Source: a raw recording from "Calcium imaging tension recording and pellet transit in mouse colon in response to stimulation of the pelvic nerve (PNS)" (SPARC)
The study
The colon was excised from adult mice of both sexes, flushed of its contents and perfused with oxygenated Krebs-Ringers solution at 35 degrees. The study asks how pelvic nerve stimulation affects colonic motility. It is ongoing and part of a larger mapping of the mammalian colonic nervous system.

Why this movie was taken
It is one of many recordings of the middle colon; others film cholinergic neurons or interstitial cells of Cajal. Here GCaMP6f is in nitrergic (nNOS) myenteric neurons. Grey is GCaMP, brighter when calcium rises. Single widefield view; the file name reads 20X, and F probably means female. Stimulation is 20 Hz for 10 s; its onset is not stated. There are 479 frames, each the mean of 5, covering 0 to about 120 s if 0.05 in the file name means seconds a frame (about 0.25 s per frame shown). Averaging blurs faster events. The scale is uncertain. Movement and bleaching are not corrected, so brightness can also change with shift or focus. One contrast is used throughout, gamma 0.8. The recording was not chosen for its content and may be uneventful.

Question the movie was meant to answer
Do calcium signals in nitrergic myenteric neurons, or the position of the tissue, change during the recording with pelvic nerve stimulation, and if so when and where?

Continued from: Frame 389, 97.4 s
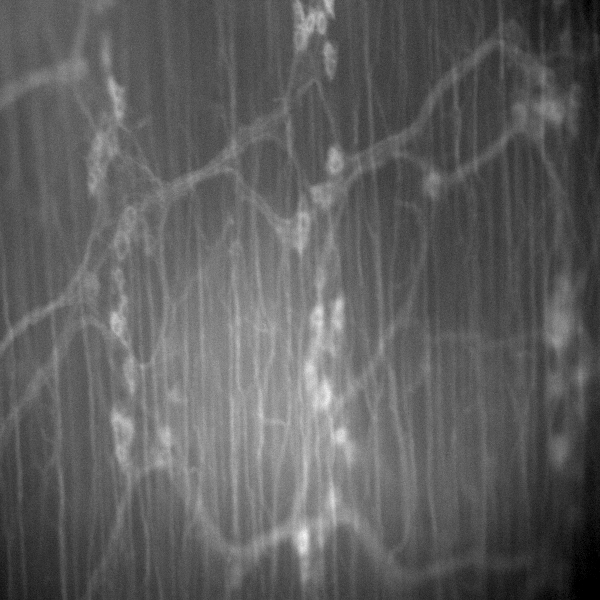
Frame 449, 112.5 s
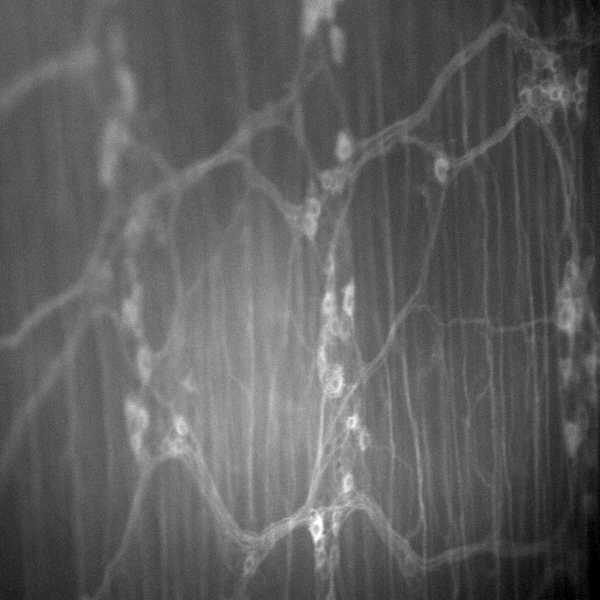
The colon wall settles into a smaller back-and-forth movement, probably along the gut. The plexus travels about 6% of the field by 104.9 s, returns about 7% by 110 s, then starts forward again. The chains keep their spacing to within about 1% between the end states and turn only about 1 degree, so the shortening suspected at 97.4 s does not build. Weak rhythmic muscle activity outside the view could rock the tissue like this.

Focus also shifts between layers. By 99.9 s the lower and right ganglia have nuclear rings; at 107.4 s they blur while the central circumferential axons and their cross-branch are crisp, and by 112.5 s the rings return. This again supports motor axons and plexus lying at different depths, moved by the wall or by refocusing.

At 99.9 and 112.5 s, with similar focus and position, the lower central neurons look much alike, so their apparent brightening at 97.4 s was probably optical. No sustained nitrergic calcium rise is evident; brief transients could be missed.

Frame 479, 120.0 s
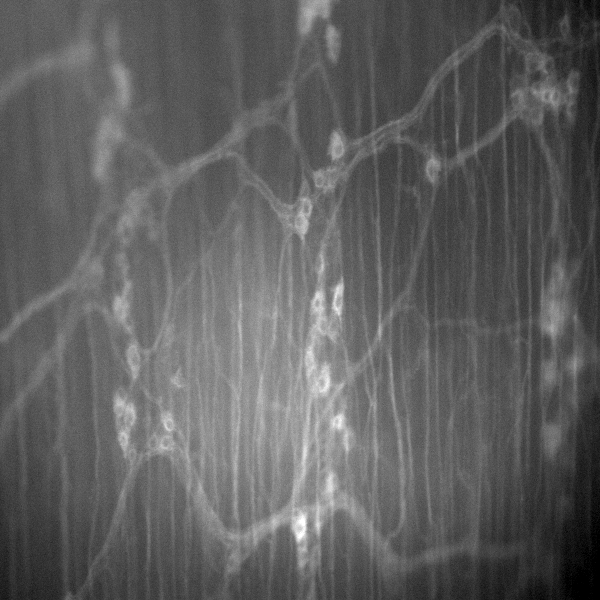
The colon wall keeps rocking, probably along the gut. The plexus is carried on by about 4 to 5% of the field, slows to a turn near 116 s, then returns about 6 to 7% by 120 s. This is the third such turning point after those near 93 and 105 s, at intervals of about 12 s, which suggests rhythmic muscle activity. In a similar preparation small movements of this kind persist without nerve activity and accompany calcium waves in interstitial cells, though about twice as often (PMC11937701), so a myogenic origin is likely but not shown here.

Lower ganglia travel farther than upper ones, and the lower chains end about 3% closer, so the near-constant spacing at 112.5 s does not fully hold. Slight turning, shear, tilt or weak longitudinal shortening could contribute.

Circumferential axons sharpen at the turn, soften during the fastest return and resolve again by 120 s, so smear probably contributes. The lower strand stays soft from 117.5 s while left-chain neurons regain nuclear rings, which shows depth or tilt too.

The bright lower neuron fills in as it blurs, and no nitrergic calcium rise is separable. Over 120 s the tissue clearly moves, while nitrergic recruitment and any pelvic nerve effect remain unproven from this movie alone.

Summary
Nitrergic myenteric neurons can receive input driven by pelvic nerves and, mostly as inhibitory motor neurons, release nitric oxide that relaxes colonic muscle. Here GCaMP shows their ganglia, linking strands and fine, probably circumferential motor axons, which often focus at a different depth from the plexus.

The wall was already moving by 2.5 s and mainly rocked along the probable gut axis until 38.7 s. From about 39 s it slid some three-quarters of the field, paused near 47 s, and swung back until 67 s. As it paused, the tissue began to shorten around the circumference, reaching about 13% by 55 s and holding this until about 71 s, while part of it lengthened by about a quarter along the gut. Between 72 and 82 s it recovered most of its original shape. It then rocked about every 12 s, and ended within a tenth of the field of its starting place. The sequence resembles a neurogenic contraction: longitudinal muscle first, then a held circular contraction, then relaxation (compare PMC11937701). No calcium response was separable from motion, focus and uneven light.

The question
The movie answers partly. Tissue position clearly changes: early rocking (0 to 38.7 s), the large slide and return (about 39 to 67 s), held circumferential contraction (about 47 to 71 s), its release (72 to 82 s) and a near-return by 120 s. The onset of stimulation is not stated. Five other recordings with pelvic nerve stimulation, three of them of nitrergic neurons, also show smaller movement first and a large excursion beginning at about 29 to 35 s. This supports an evoked contraction, but no unstimulated recording was compared.

Calcium is unresolved. Neurons brightening from 63.8 to 67.3 s did so together and in proportion to the tissue around them. An isolated neuron bright from about 46 to 50 s exceeded the display range and was equally bright at the same place before and after. The bright lower neuron was near the display limit early on, so a rise could be hidden. The whole field brightened until 53 s, which crowding, depth or axonal calcium could cause. In similar tissue some nitrergic neurons fall silent just before a contraction and others respond just after it starts (PMC11937701), when these neurons were blurred or out of view.

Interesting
1. A chain shortened 13% around the gut for over 15 s while the tissue beside it lengthened by a quarter along it, and both then recovered. I am confident of the strain and fairly confident that circular muscle contracted. Whether nitrergic neurons end the contraction is unknown; silencing them while tracking strain and tension in both axes would test this.

2. At 38.7 and 67.3 s, a thin process leaves a plexus strand, runs along the gut across circumferential axons and gives side branches among them. It may distribute inhibitory output to several muscle bundles. The branching is moderately clear, its function a guess. Single-cell filling and confocal stacks would trace it.

3. Turning points near 93, 105 and 116 s are about 12 s apart, and the nitrergic recordings compared rock every 11 to 13 s late on. A myogenic rhythm is likely. Recordings before and after tetrodotoxin, with interstitial-cell imaging, could test this.

